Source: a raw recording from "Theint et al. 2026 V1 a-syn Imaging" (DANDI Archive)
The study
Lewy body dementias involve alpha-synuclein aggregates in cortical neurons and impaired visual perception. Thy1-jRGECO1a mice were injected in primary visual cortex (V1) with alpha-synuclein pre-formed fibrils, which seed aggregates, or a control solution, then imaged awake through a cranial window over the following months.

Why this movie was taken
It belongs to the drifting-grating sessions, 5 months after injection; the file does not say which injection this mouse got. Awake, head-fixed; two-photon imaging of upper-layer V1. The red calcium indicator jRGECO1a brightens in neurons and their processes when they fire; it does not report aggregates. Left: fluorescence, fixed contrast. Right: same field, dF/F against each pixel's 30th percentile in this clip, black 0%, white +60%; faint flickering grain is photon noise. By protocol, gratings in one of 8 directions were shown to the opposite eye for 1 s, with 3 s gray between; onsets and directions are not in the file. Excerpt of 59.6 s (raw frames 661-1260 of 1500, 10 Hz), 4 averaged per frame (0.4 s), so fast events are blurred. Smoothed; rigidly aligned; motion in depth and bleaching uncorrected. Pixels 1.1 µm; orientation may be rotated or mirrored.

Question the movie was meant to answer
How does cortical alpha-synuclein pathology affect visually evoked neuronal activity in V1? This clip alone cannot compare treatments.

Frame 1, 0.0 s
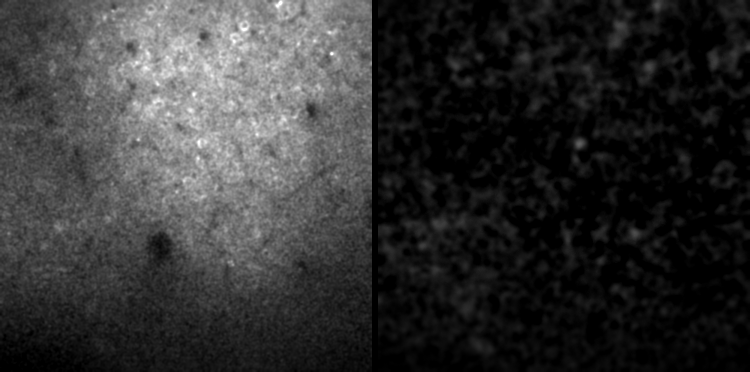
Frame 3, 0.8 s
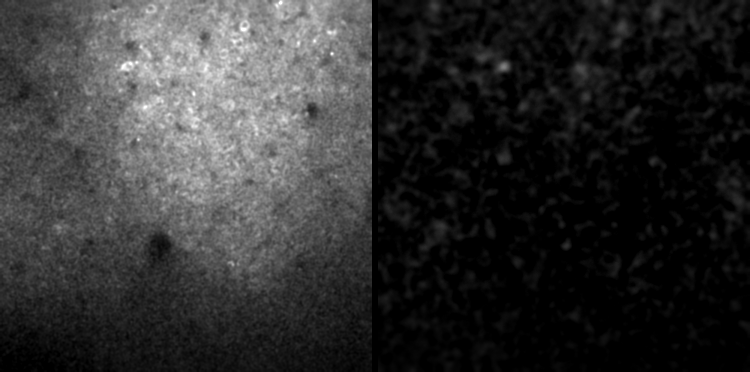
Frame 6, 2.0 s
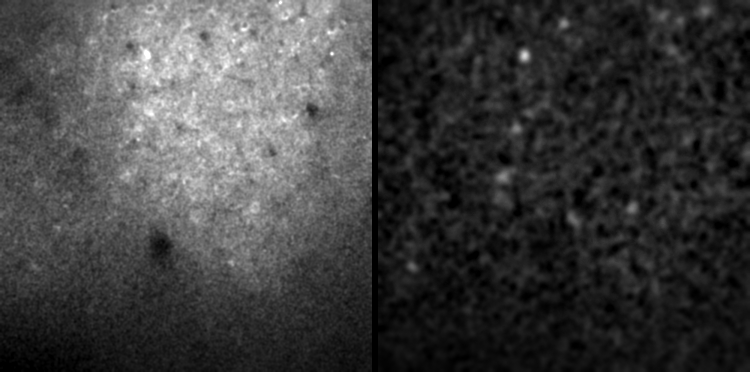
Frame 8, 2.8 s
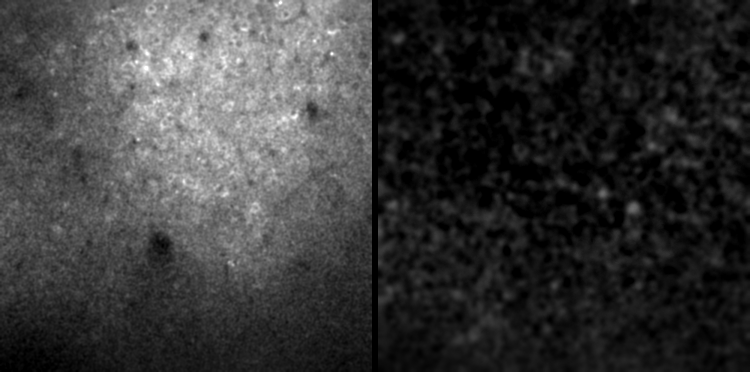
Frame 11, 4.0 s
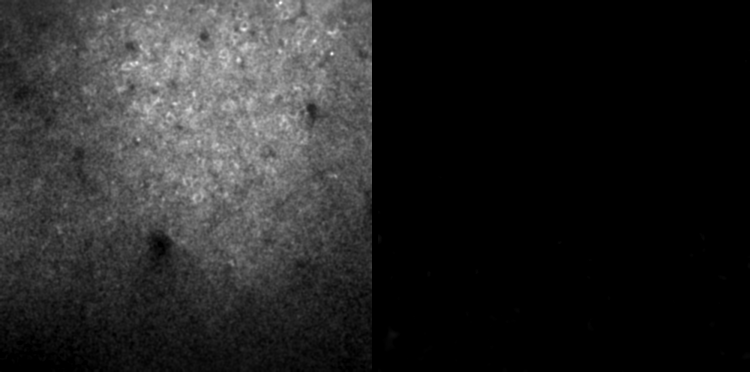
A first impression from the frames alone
Selective neurons recur every 3 cycles (12 s) and every 8 cycles (32 s), suggesting that the grating order repeats. Seen: the inner side cell fires at 10.0, 22.8, 42.4 and 54.4 s. Those are cycles 2, 5, 10 and 13, so the second pair repeats the first after 32 s. The mid-field soma is up at 3.2, 15.2, 27.2, 47.6 and 59.2-59.6 s and weakly at 34.4 s (cycles 0, 3, 6, 11, 14 and 8), which is the set 0, 3, 6 modulo 8. Its 31.2 s response (cycle 7) is the one exception. Background: 8 directions at 4 s each take 32 s. Inference: the directions may run in a fixed repeating order, and cycles three apart may carry similar or opposite directions. One order that would do this steps by 135 degrees, so three cycles later the direction has moved by only 45 degrees. If so, relative tuning could be recovered without the missing stimulus log. The notes call the side cell selective but do not report the 8-cycle repeat. The sample is few events in few cells, chosen by eye, and at least one strong cell (13.2-13.6 s) does not visibly repeat at 45.6 s.

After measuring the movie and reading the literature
Visual neurons suggest gratings repeat every 32 seconds
Although the stimulus log is missing, in this recording all 7 pairs of gratings that can be compared 32 seconds apart lit up matching sets of visual-cortex spots, so the eight grating directions were very probably shown in one repeating order.

The test that would settle the cause, comparison with the stimulus log, cannot be run, and the source Methods could not be opened. Only 15 of about 37 trials were available.

Mouse V1 neurons prefer particular directions or orientations of a moving grating (established knowledge). If directions are reshuffled every block, the active set should recur irregularly; if one order repeats, it should recur every eighth grating, here every 32 s. The first reader suspected repetition from three cells picked by eye.

The field brightens every 4.0 s. One of the three cells behaves as described: the inner side cell fires only in cycles 2, 5, 10 and 13. The mid-field soma also responds at 20, 31.2 and 51.2 s, so its tidy set fails, and the outer cell shows no overall repeat.

The conclusion nevertheless survives without those cells. I took 120 automatically chosen bright spots, removed local surround, slow drift and the average trial response, and compared the active pattern between cycles. Of 7 testable pairs eight cycles apart, 7 match better than at 7 or 9 cycles, and in 5 the cycle eight later is the best match of all. Shuffling cycles gives p=0.0003, or 0.002 allowing for the choice of separation. About 15 of 120 spots repeat strongly where 5 are expected.

Mouse 306 gives the same answer (6 of 7). The second session of this mouse is moderate and depends on detrending; mice 967 and 594 are weak. A black-screen clip of this mouse shows nothing (2 of 7 best matches, p=0.38). So a repeating order is well supported in 2 of 5 grating movies and plausible in the other 3. That stimulus order is the cause is inferred.

Drift cannot produce a match confined to eight cycles, and four-frame averaging, which locks exactly ten frames to a trial, would affect all trial multiples equally.

The second part, a constant 135° step, is only suggestive. It beats shuffled cycles in 4 of 5 grating movies, but ranks 25th to 41st of 2,520 orders, mouse 594 contradicts it, a 45° step does as well in mouse 306, and this mouse lacks the expected match four trials apart. An arbitrary fixed order is likelier.

Fixed sequences are ordinary: PMC8397766 showed 12 directions in order, 8 times. This concerns the protocol rather than cortex. It is useful for re-analysing the deposit and as a caution: with a fixed order, tuning is confounded with adaptation to, or expectation from, the previous grating (inference; compare PMC9981605).

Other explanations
1. Chance or eye-picked cells, about 2% for main: against, automatic spots, named cells removed p=0.0005, chosen-lag p=0.002.
2. Order reshuffled in each block of 8, about 4% for main: against, reshuffling the second pass gives p=0.0004 in main and 306. Still open for 967 (0.064) and partly for 594.
3. Internal or arousal rhythm near 32 s, about 2%: should be broad and also present in the black-screen clip; neither seen. The control is one clip, from 4 months and with no trial structure.
4. Imaging or processing artefact, about 1%: drift raises short lags and hid lag 8 in 973's second session; detrending lowers short lags, so lag 8 was compared with lags 7 and 9. Averaging 4 raw frames makes exactly 10 frames per trial, which can produce trial-locked similarity at every multiple of 4 s, but not at 8 trials alone; the trial average was removed. The excerpt gives only 7 pairs. No frozen frames; saturated pixels 0.05%.
5. A fixed arbitrary order rather than a constant 135° step: likelier than 135° on present data.

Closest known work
Nearest, PMC8397766 (opened, passages): mouse V1 two-photon, 12 grating directions presented in order, 8 repeats; grating responses highly stable across sessions. Same: a fixed repeating sequence. Differs: order stated, 30° steps, GCaMP6s. New here: only that this deposit's unlogged sequence appears to repeat every 8 trials.
PMC9981605 (opened, passages): random versus rotating gratings; predictability changes orientation gain. Differs: order designed and known.
PMC10959658 (opened, passages): circular stimulus layout recovered from V1 population activity; trial angles known and random.
PMC6181368 (opened, passages): Thy1-jRGECO1a V1, 8 directions, tuned cells; no order in passages read.
PMC12324519: tried, not openable.

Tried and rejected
- Undetrended analysis: lag 8 visible in main (p=0.002) and 306 (p=0.0002), not in 973's second session (0.42), 967 (0.60) or 594 (0.37). Replaced by detrending, both reported.
- Plain z for lag 8: inflated by detrending; replaced by neighbour contrast and chosen-lag p.
- Exact order from all 2,520 orders: not unique, rejected.
- Spatial halves, undetrended: lag 8 above lags 7 and 9 in left, right, top and weakly in bottom (-0.10 vs -0.16, -0.21).
- Excess at lags 5, 11, 13: p=0.011 main, 0.025 in 967, but 0.14 in 973's second session, 0.33 in 306, 0.83 in 594.
- Spots with r>0.7 not above chance in 973's second session (7 vs 5.0), 967 (8 vs 5.0) and 594 (11 vs 5.6, p=0.056).
- Positive control: copying the first pass into 12 of 120 spots is detected in 97-100% of trials, but copies carry identical noise, so this overstates sensitivity.
- Lag 16 and all 37 cycles: not possible with 15 cycles per clip.

